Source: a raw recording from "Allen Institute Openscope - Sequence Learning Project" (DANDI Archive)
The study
Head-fixed mice on a running wheel passively watch three 2 s natural movie clips (A, B, C) while four visual cortical areas are imaged at two depths each. It asks whether neurons come to predict a trained sequence, and whether this is common to several areas.

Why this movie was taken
One of many recordings before, during and after training, not chosen for what it shows. Awake female mouse 703102 (Cux2-CreERT2;Camk2a-tTA;Ai93), lateromedial visual cortex (LM), 162 µm deep, 51 min into a training session with no earlier one on record; random order after 500 A-B-C repeats. GCaMP6f in upper-layer excitatory neurons brightens when a cell fires. Left: fluorescence; right: dF/F against each pixel's clip median (black 0%, white +60%), so steady brightness is dark; flickering speckle is noise. 142 frames, about 0.42 s apart (4 raw frames averaged), 0-59.32 s, smoothed; 1.21 µm/pixel. Onsets (s): C -1.2, grey 0.8, A 2.8, C 4.8, A 6.8, grey 8.8, 10.8, B 12.8, A 14.8, 16.8, B 18.8, C 20.8, grey 22.8, B 24.8, 26.8, A 28.8, grey 30.8, C 32.8, grey 34.8, 36.8, C 38.8, 40.8, B 42.8, A 44.8, grey 46.8, 48.8, A 50.8, grey 52.8, C 54.8, 56.8, grey 58.8. Running (cm/s): 54-63 to 15 s, 55 to 11 over 12-21 s, 15-24 to 39 s, then 39-48.

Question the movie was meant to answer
Which cells change in fluorescence, when, and does this relate to clips, grey screen or running?

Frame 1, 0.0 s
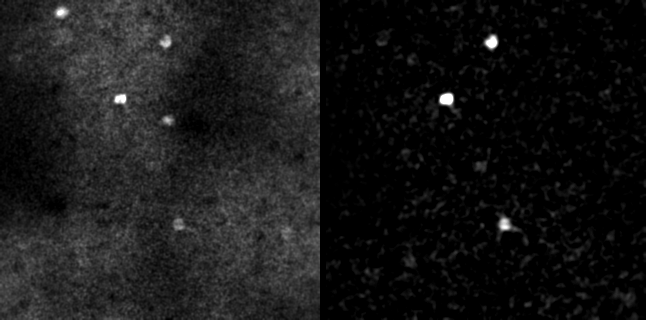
This is layer 2/3 of LM, a higher visual area, where excitatory neurons receive input from primary visual cortex, local partners and feedback, along with neuromodulatory drive that rises with running. When such a neuron spikes, calcium enters and GCaMP6f brightens within a fraction of a second, then fades over roughly a second, so closely spaced spikes merge. Somata stand out from a diffuse haze that is probably neuropil, the mesh of labelled dendrites and axons, and the dark patches are probably shadows of overlying blood vessels. With the clips now in random order, the recording can test whether cells follow a clip, the grey screen or running.

The mouse is running fast, 1.2 s into clip C, and activity is sparse: three somata are well above their own medians, two strongly and a lower one more moderately. The lower cell's signal extends into thin processes, probably proximal dendrites carrying calcium from the same firing. Two other somata, one at the upper edge and one beside a dark vessel-like patch, are bright in raw fluorescence yet dark in dF/F, so they sit near their usual level; high resting calcium or strong indicator expression could explain that. One frame cannot separate a response to C from running-related or spontaneous firing.

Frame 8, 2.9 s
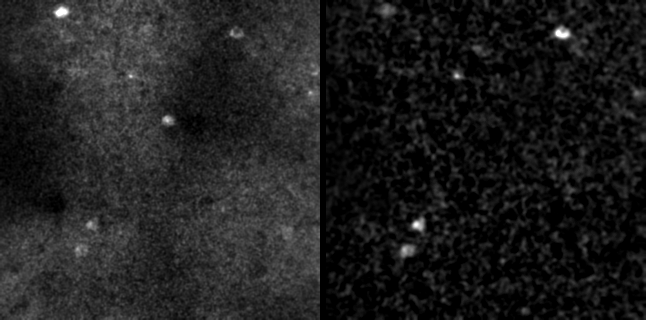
LM changes which neurons are active as the screen goes from C through grey to A. The three early cells did not peak together: the upper one had mostly faded by 0.4 s, the middle one was fading, and the lower one was still rising. All were near baseline by about 0.8 s, as grey began, so their firing probably fell off during the last moments of C, perhaps because each follows a different moment of the clip. Running stayed fast throughout, so speed alone does not explain their silence.

Grey was nearly silent apart from one weak cell near the left edge at 2.1-2.5 s and a small rise in the steadily bright upper-edge soma from 2.5 s, before the clip changed. Just after A begins, a different group lights up: a ring-like soma at upper right, where GCaMP6f is probably excluded from the nucleus, an adjacent lower-left pair, and a tiny spot, perhaps a dendrite. The diffuse background also rises by about 2-3%, possibly shared input to the neuropil. The timing suits a response to A's onset, but one presentation cannot establish this.

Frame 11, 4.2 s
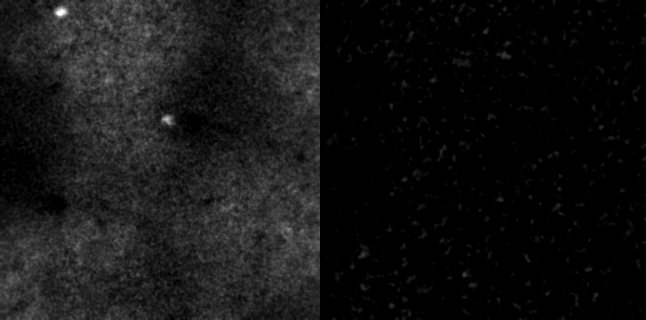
Activity in LM passes from the onset group to a later cell, then nearly stops while clip A is still playing. The ring-like cell fades first, dimming by 3.4 s and gone by 3.8 s. The lower-left pair stays bright through 3.4 s, then drops to almost nothing. A soma in the lower right of the field appears at 3.4 s, holds at 3.8 s and is back near baseline by 4.2 s. Declines this quick suggest brief bursts followed by calcium clearance. The staggered order again fits cells that prefer different moments of a clip, though chance firing remains possible.

The neuropil haze rises about 2.5% at A's onset and then falls to about 4% below its usual level, lower than in the grey just before. A fading onset input alone would only bring it back to the grey level, so A probably also withdraws shared drive or recruits inhibition. The two steadily bright somata barely change, which argues against a large focus shift. Fast running continues, so running alone does not keep these cells active. A's return at 6.8 s will test whether this order repeats.

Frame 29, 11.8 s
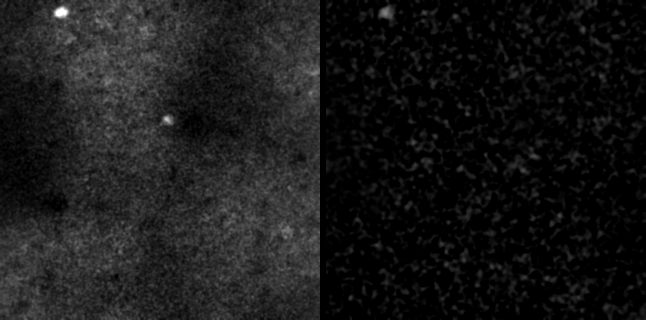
LM replays the first C's cells in the same order when C returns, so these neurons follow C itself. The clip opens with a strong central ring-like soma and a bottom-edge one at 5.0 s, a phase of C not sampled before. A soma high in the field joins at 5.5 s; it is the first C's upper cell, in the same place. The first C's middle cell fires strongly 1.1 s into the clip, at 5.9 s, and its lower cell at 6.3 s as the other two fade. By 6.7 s little remains, so each cell probably fires at its own moment of C.

A's order also repeats, more weakly. The lower-left pair and the ring-like upper-right cell are faintly up at 7.2 s, then the later lower-right soma at 7.6 s, with a right-edge cell that is now strong. A grey interlude brings near silence at 9.3 s, broken by one soma at 10.1-10.5 s. The steadily bright upper-edge soma climbs from about 10.9 s to roughly 10% above its median at 11.8 s while the other bright soma does not, so it is probably firing without visual drive. Fast running persists, again not sufficient to drive most cells.

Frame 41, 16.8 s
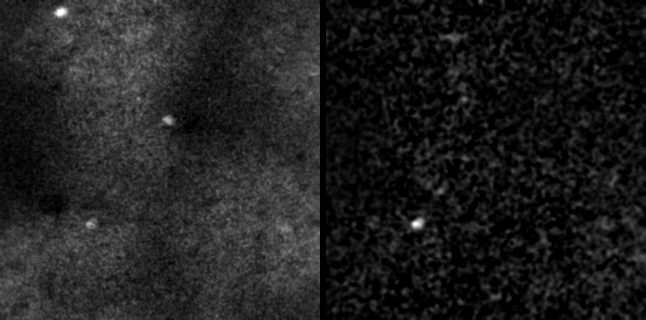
LM's upper-layer cells leave grey-screen quiet and respond to B with a rapidly changing set of neurons. The steadily bright upper-edge soma stays raised late in grey, at 12.6 s, then returns to its median as B plays. At 13.0 s, 0.2 s into B, a lower-right soma fires strongly with calcium in its dendrites, alongside a briefer upper one. By 14.3 s the lower-right cell has mostly faded, while a soma near the upper edge, another at the right edge and a ring-like one on the right are active. A triangular lower soma then becomes strong around B's end, at 14.7 s, and carries over into A at 15.1 s, so A's onset probably did not start it. This turnover suggests cells tuned to different moments of B, but it is B's first showing here.

The neuropil stays 2-3% up for about the first second of B, much longer than at A's onset. In A, the lower-left pair is faint at 15.1 s and the later right-of-centre and right-edge cells follow at 15.6 s; LM is almost silent by 16.0 s. The upper cell of the pair brightens at 16.8 s as A restarts, with neuropil rising too. Running is slowing, so behavioural state may also contribute.

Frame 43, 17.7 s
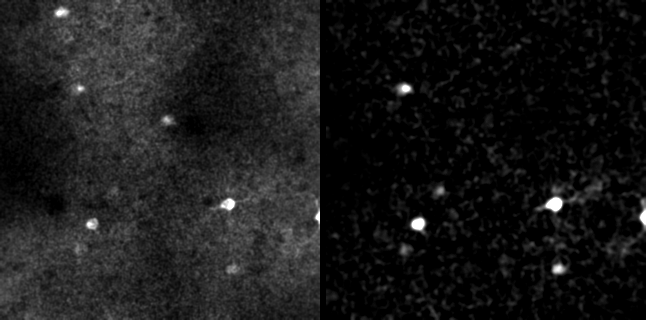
LM's upper-layer cells fire in a staggered sequence during the first 0.9 s of the repeated A. The lower-left soma brightens sharply by 17.2 s and remains strong at 17.7 s, which favours a response to the restart, although its earlier rise began around the clip boundary. A neighbour just below it peaks at 17.2 s and fades by 17.7 s. Together they are the lower-left pair of the earlier A onsets, in the same places, so A drives them repeatably and here more strongly than when A followed C or B.

A second wave follows: a soma right of centre goes from moderate to very strong, with calcium signal extending into proximal processes, while cells at the right edge, lower right and upper left become strong by 17.7 s. The right-of-centre soma is the first A's later lower-right cell, about four times stronger now. The first A's ring-like upper-right cell is not active here, so the repeat is partial; that A followed grey, which may be what it needs. Neuropil falls as these somata rise, and the mouse is slowing, so neither a field-wide brightening nor faster running explains the activity.

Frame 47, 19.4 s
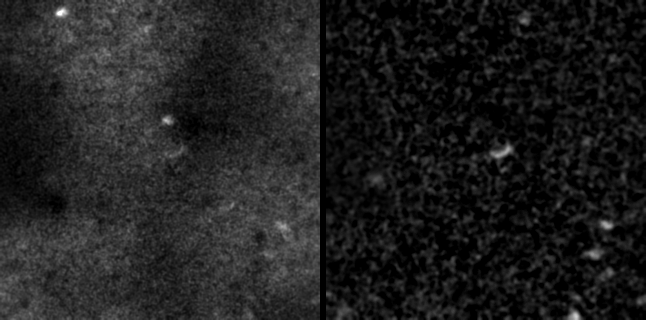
LM's upper-layer cells end their A response and enter B with only weak activity. The upper-left soma is nearly at baseline by 18.1 s, and the strong right-of-centre cell, its right-edge companion and the lower-left soma dim steeply to traces by 18.5 s, as expected if firing stops and calcium is cleared. A late pair takes over: a neighbour of the right-of-centre cell is active mainly at 18.1 s, while an upper-right soma lasts through 18.5 s, extending the staggered order toward A's end.

Just after B begins, at 18.9 s, a cell at the lower-right corner is active with several faint ones, including a compact soma near the centre. By 19.4 s this central signal becomes a crescent as a second, adjacent source brightens beside it, so it is probably two neighbouring cells rather than one. The lower-right soma that led the first B is active again at the same delay, but at about a quarter of its earlier strength. Slower running, adaptation or trial-to-trial variability could explain the weaker response.

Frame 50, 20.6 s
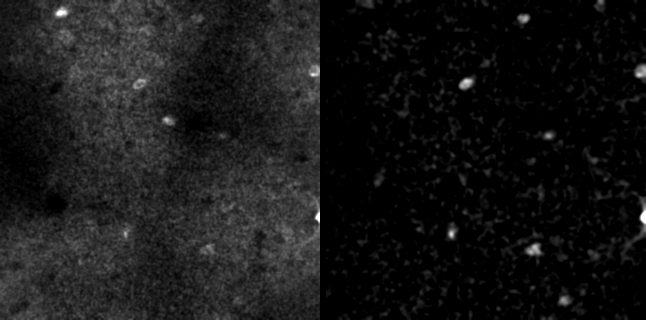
LM's upper-layer cells turn over during B, with a new group joining around C's onset. Near the centre, firing passes from one cell to its neighbour: the first soma is back near baseline by 19.8 s, while the adjacent one peaks with a thin process, probably a dendrite, and is gone by 20.2 s. The lower-right cells fade too, while a left-hand soma is active briefly at 19.8-20.2 s.

A soma near the upper edge builds to a peak at 20.2 s, 1.4 s into B. It is the same upper-edge cell that was active at this delay in the first B, with about the same strength although the mouse is now much slower, so B's content probably drives it. By 20.6 s, a very strong right-edge neuron, also active in mid-A, has calcium in its processes, joined by a ring-like soma, the triangular lower cell of the first B's end and several others. Late-B features probably drive them, though averaging near the boundary leaves some doubt. The neuropil is lower and running is near its slowest, so neither a broad brightening nor fast running is needed for this activity.

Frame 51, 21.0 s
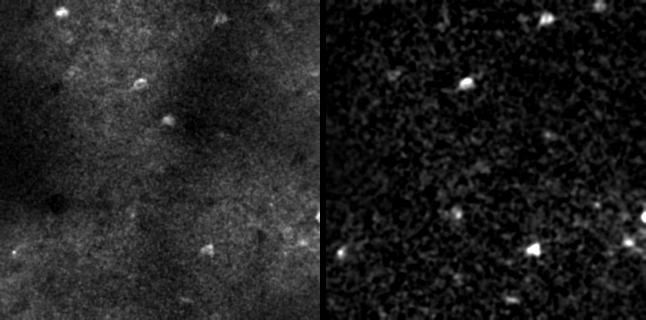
LM's upper-layer cells carry some late-B activity into C while other cells join as the clip changes. The ring-like soma and the triangular lower one, both already up at 20.6 s, strengthen by 21.0 s, 0.2 s into C, so C's onset probably did not start their firing, though it may add to it. The right-edge neuron stays very bright while its processes dim, perhaps because thin dendrites clear calcium faster than the soma. Its companion higher on the right edge has gone. The late-B upper-edge cell also drops out as a neighbouring soma rises, the bottom-edge soma of the previous C's onset returns, and new signals appear at lower left and lower right.

Neuropil rises about 3%, as at A's onsets, suggesting a shared clip-change input. By chance A, B and C have now run in the trained order, so cells rising before C could be anticipating it. The triangular cell also fired at the end of the first B, which A followed, so C's arrival is not needed. Late-B content and a learned expectation of C would both make it fire at the end of any B, so these data cannot separate them.

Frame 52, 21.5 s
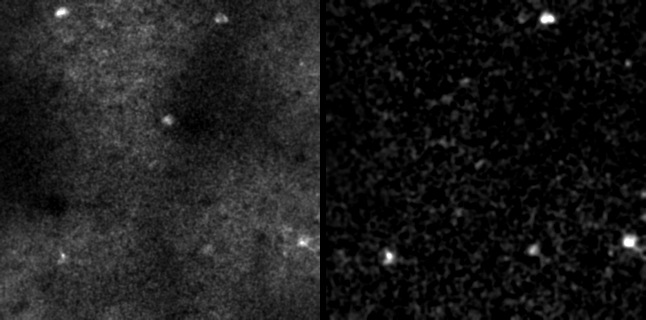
LM's upper-layer cells hand over from the group active around B's end to a smaller one within C. The ring-like soma falls to a trace, the right-edge neuron almost disappears and the triangular cell dims but stays visible. These cells probably stopped firing near the clip change and cleared their calcium, which weakens the idea that C's onset added much to their response. The two steadily bright somata hold their level, arguing against a focus shift.

The soma near the upper edge and the lower-right one, both already rising at 21.0 s, strengthen by 21.5 s, 0.7 s into C, and the lower-right one shows a thin process. A compact lower-left cell lights up as another further left goes silent. This C differs from the previous one in its balance. The lower-right cell was only faint then, and the upper-edge one is not the upper soma active at this delay before, which stays quiet. The central ring-like partner is in place but reaches only about 12% instead of nearly 60%. The mouse has slowed from about 55 to 11-15 cm/s and B rather than A came first, so state or context may reweight C's cells.

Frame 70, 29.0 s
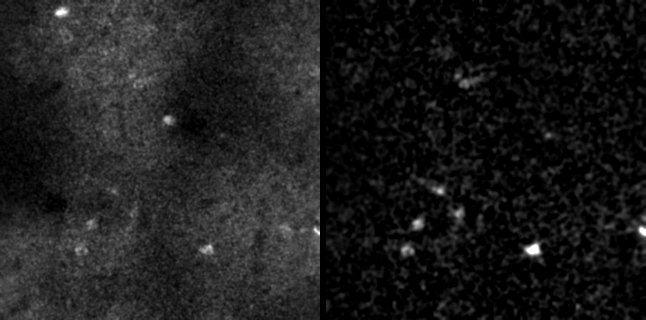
LM's upper-layer cells finish C, quieten in grey, then follow two successive Bs and the start of A. The middle soma of the first C fires at full strength again at 21.9 s, 1.1 s into the clip, so C drives it even at slow running; it decays through 22.7-23.1 s. A lower-left soma is then active at 23.1-24.0 s, just after C gives way to grey, perhaps a response to the offset, and the rest of grey is almost empty. The lower-right B soma fires very strongly 0.4 s into the first B and at 0.1-0.5 s into the second, as in the earliest B, so its early-B timing is reliable. The late-B upper-edge cell is active in both Bs, with nearly equal strength.

The triangular cell rises around the end of each B and is strong at 26.9 and 29.0 s, just after the change to B and then to A. It has now done so before A, C, B and A, which fits late-B content, or the end of B, whatever follows. The lower-left pair at 29.0 s matches earlier A onsets in position, supporting repeatable A drive. Running is slow throughout, so strong activity does not require fast running.

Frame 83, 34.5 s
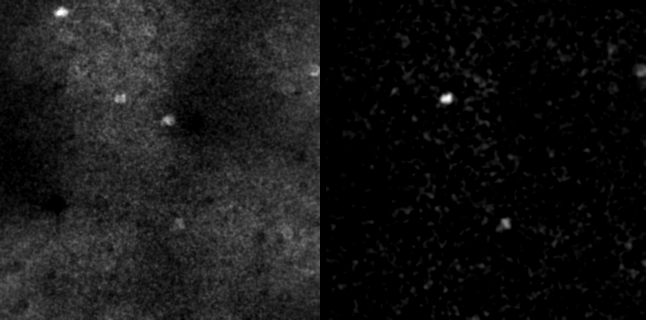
LM's upper-layer cells move from A's onset group to a strong mid-A cell, fall silent in grey, then respond to C. The right-of-centre soma fires very strongly from 29.4 s, 0.6 s into A, and still at 29.9 s, by when the triangular cell and lower-left pair are nearly gone. It is the same soma that fired at this delay in the A that began at 16.8 s, so the onset pair followed by this cell is a repeatable A sequence. By 30.7 s it has faded to a trace, while a lower-right corner cell is briefly active at 30.7-31.1 s, from late A or its offset.

Grey is empty at 32.0 s, and only faint signals are present as C begins. At 33.2 s, 0.4 s into C, the lower-right soma with its processes and an upper-edge soma are strong, as in the previous slow-running C, while the upper-left, central ring-like and bottom-edge cells are weaker. The C soma that fires about 1.2 s in then peaks at 34.1 s and dims by 34.5 s, alongside the lower central cell: the same two cells as in the first C. Running stays slow, so these changes probably follow the screen.

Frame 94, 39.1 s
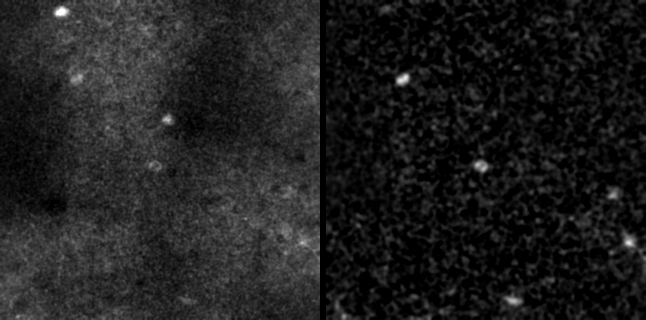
LM's upper-layer neurons fall almost silent through grey, then C's onset group fires as the mouse speeds up. The upper and lower central C cells are nearly gone by 35.3 s, when one lower-left soma is active 0.5 s into grey. The same soma fired just after C gave way to grey at 22.8 s, so it may respond to C's end; it is gone by 36.2 s. The steadily bright upper-edge soma rises slightly at 37.4 s, as it did more strongly in an earlier grey, so it probably fires without visual drive.

At 37.9-38.3 s, before C, a soma in the lower part of the field is briefly active as the neuropil rises by about 1.6%, which it did not do in earlier greys. Arousal with the coming run is a likely cause, chance less so. That soma is gone by 38.7 s. It is not the bottom-edge C cell, which lies about 13 µm away and is silent until C. By 39.1 s, 0.3 s into C, the bottom-edge, upper-left, central ring-like and lower-right cells are active, with another on the right. The same core group fired at C's onset during steady fast running and during slow running, so C probably recruits it and faster running at most scales it.

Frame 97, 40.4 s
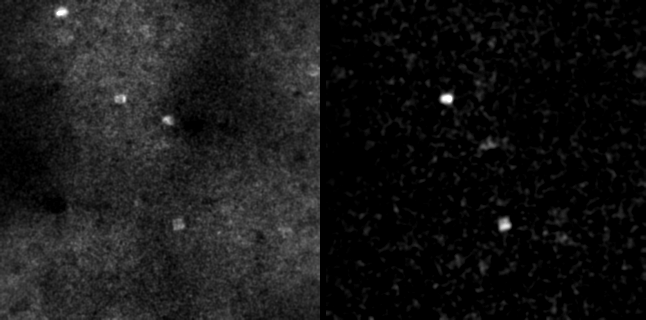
LM's upper-layer cells hand over from the group active around C's onset to cells firing later in the clip. The upper-left soma and upper right-hand cell drop out by 39.5 s. The central ring-like cell and bottom cell fade to traces, and the lower right-hand cell outlasts them but is gone by 40.0 s. A lower-left soma is active only at 39.5 s; it is the cell that joined the C that began at 20.8 s at about this delay.

An upper soma, faint at 39.5 s, becomes very strong 1.2 s into C, alongside a weaker upper-edge neighbour. It is dimming at 1.6 s as the lower central cell lights up. The same two cells gave this order in the previous C while the mouse ran slowly, so C itself probably drives it. The upper-edge neighbour, strong in the two fast-running Cs at the start, was almost absent in both slow-running ones, so faster running may restore its response. The neuropil falls back despite faster running, so speed alone does not sustain its earlier rise; similar rises at C's onset during slow running favour the clip as the cause.

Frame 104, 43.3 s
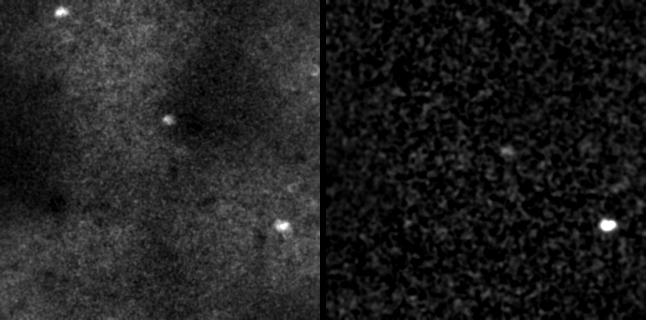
LM's upper-layer cells replay C's sequence when the clip repeats, more evidence that C itself drives it. The late pair, an upper soma and a lower central one, falls to traces by 40.8 s. At 41.2 s, 0.4 s into the second C, the early group returns in the same places. The upper-left and bottom-edge somata are weaker than at the previous onset, the central ring-like and lower-right ones are as strong, and a triangular top-edge one is stronger, so the group does not simply adapt. Running is now steadily fast, so this recurrence favours C over a locomotion-onset transient.

The upper soma is already strong at 0.9 s, with the upper-edge neighbour, and the lower central one follows at 1.3 s. The upper cell again dims first, so the match rests on the same somata, with no obvious adaptation. A right-edge cell joins this time, so the repeat is imperfect.

Most activity collapses as B begins. By 43.3 s, 0.5 s into B, the lower-right soma that led earlier Bs fires very strongly, with the faint central cell also seen early in B before. B therefore drives both without the trained A before it.

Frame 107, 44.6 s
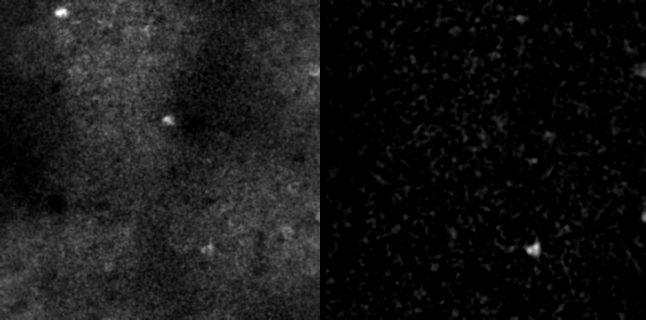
LM's upper-layer cells run through a staggered B response and end it with the late group firing just before A. The lower-right soma loses most of its signal by 1.0 s into B, as if one brief burst had ended and its calcium was being cleared. Two neighbouring upper-edge cells follow: the lower leads at 1.0 s, the upper overtakes it by 1.4 s, and both are nearly gone by 1.8 s. A left-hand soma brightens weakly alongside them.

The triangular lower cell then appears at 1.8 s, with weaker signals at two right-edge sites. The B that began at 18.8 s gave similar left-hand, upper-edge and then triangular and right-edge activity at these delays, though its right-edge response was much stronger. That B followed A while the mouse was slowing; this one follows C during faster running, so B's content probably sets the order, with gain varying between trials. The neuropil again falls late in B despite the running. Averaging near the clip boundary leaves the triangular cell's exact start uncertain.

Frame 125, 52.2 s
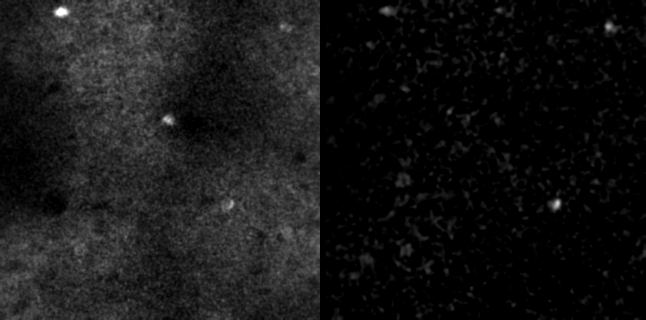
LM's upper-layer cells repeat A's early-to-late sequence across two presentations separated by a nearly silent grey period. The right-of-centre soma fires strongly at 45.4-45.9 s, 0.6-1.1 s into A, after only a weak lower-left pair. By 47.1 s it is silent, with only weak cells at the bottom and right edges just after grey begins, either leftovers of late A or responses to its offset; the same sites were active when A last gave way to grey. At 48.4 s no soma stands out despite fast running, so running alone does not drive them.

The steadily bright upper-edge soma, faintly up at 49.6 s, reaches its peak by 50.1 s, while the screen is still grey. It stays there to A's onset and then declines through the clip, so A did not trigger it and may suppress it.

At 50.9 s, as A returns, the lower-left pair is strong, with an upper-right soma, a tiny spot and raised neuropil. This closely resembles the first A's onset, also after grey. The pair is weaker when A follows B or C, and the upper-right cell is nearly absent then, so both may be boosted by the change from grey. By 52.2 s the pair has faded and the same right-of-centre soma is active, past its peak, beside a late upper-right cell. A's content probably sets this order.

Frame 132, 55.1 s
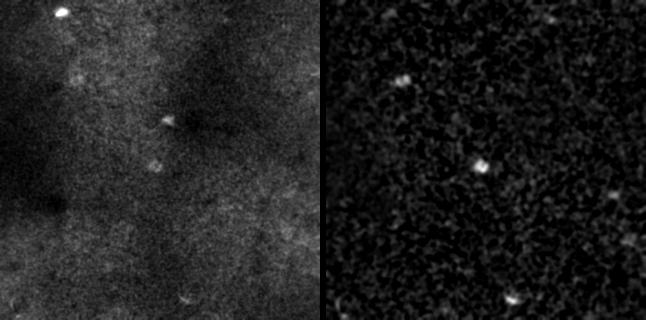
LM's upper-layer cells end A, fall nearly silent in grey, then recruit C's early group within 0.3 s of its onset. By 52.6 s the right-of-centre and late upper-right cells are dark, while a lower-left soma and weaker upper ones are briefly active before A ends. Almost all signal is gone by 53.0 s, and the sampled grey frames stay nearly empty.

At 55.1 s the upper-left, central ring-like and bottom-edge somata fire with two weaker right-hand cells, in the same places as at earlier C onsets, including the one near 39 s. Running is now fast and fairly steady, so C's onset probably drives this group without any locomotion-onset transient. None of them is clearly up at 54.7 s, and the lower soma that fired before C at 38.3 s stays silent, so nothing here suggests anticipation. The diffuse background in dF/F also rises by about 3%, probably shared input.

The upper-edge soma rises again late in grey, by about 10%, and fades as C starts. Grey may favour its firing, so calling it purely spontaneous now looks too simple.

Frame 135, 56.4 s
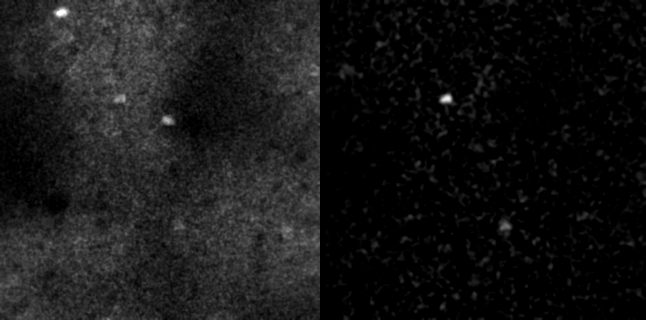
LM's upper-layer cells run through C's sequence again, handing over from the onset group to the late pair within about a second. The upper-left soma and upper right-hand cell are gone by 0.7 s into C, while the central ring-like and bottom-edge cells fade more gradually, probably because they fired longer or carried more calcium. The lower right-hand cell, faint at onset, peaks at 0.7 s and is gone by 1.2 s.

The upper soma then jumps from baseline to very strong at 1.2 s, with its upper-edge neighbour, and both fall by 1.6 s as the lower central soma begins to rise weakly. The C near 39 s gave almost the same order and delays as the mouse sped up, so C's content probably sets this timing, with each cell responding to a particular moment. The neuropil rise decays while fast running continues, which favours a transient input at C's onset over a sustained effect of speed.

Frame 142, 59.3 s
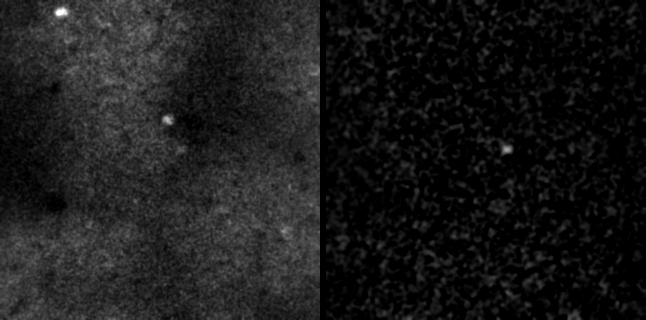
LM's upper-layer cells run through C's sequence once more as the clip repeats, then nearly fall silent as grey returns. The first C's late pair is almost gone by 56.8 s. At 57.2 s, 0.4 s into the repeat, the central ring-like and bottom-edge somata return with a small right-edge signal, but the upper-left soma is not clearly active. The upper-left and bottom cells were weaker in the earlier repeated C too, but the ring-like one was not, so adaptation of the whole group is not supported. The upper soma is very strong again with its upper-edge neighbour by 1.3 s, and dims at 1.7 s as the lower central soma reappears faintly.

A central soma appears 0.1 s into grey and is fading by 59.3 s. It sits where a cell fires weakly early in B, yet it is stronger here with no B on screen and did not fire when C gave way to grey before, so this may be a spontaneous event.

Across this minute, cell identity and timing follow clip content most closely. Grey stays sparse whether the mouse runs fast or slowly, and nothing clearly demonstrates sequence prediction.

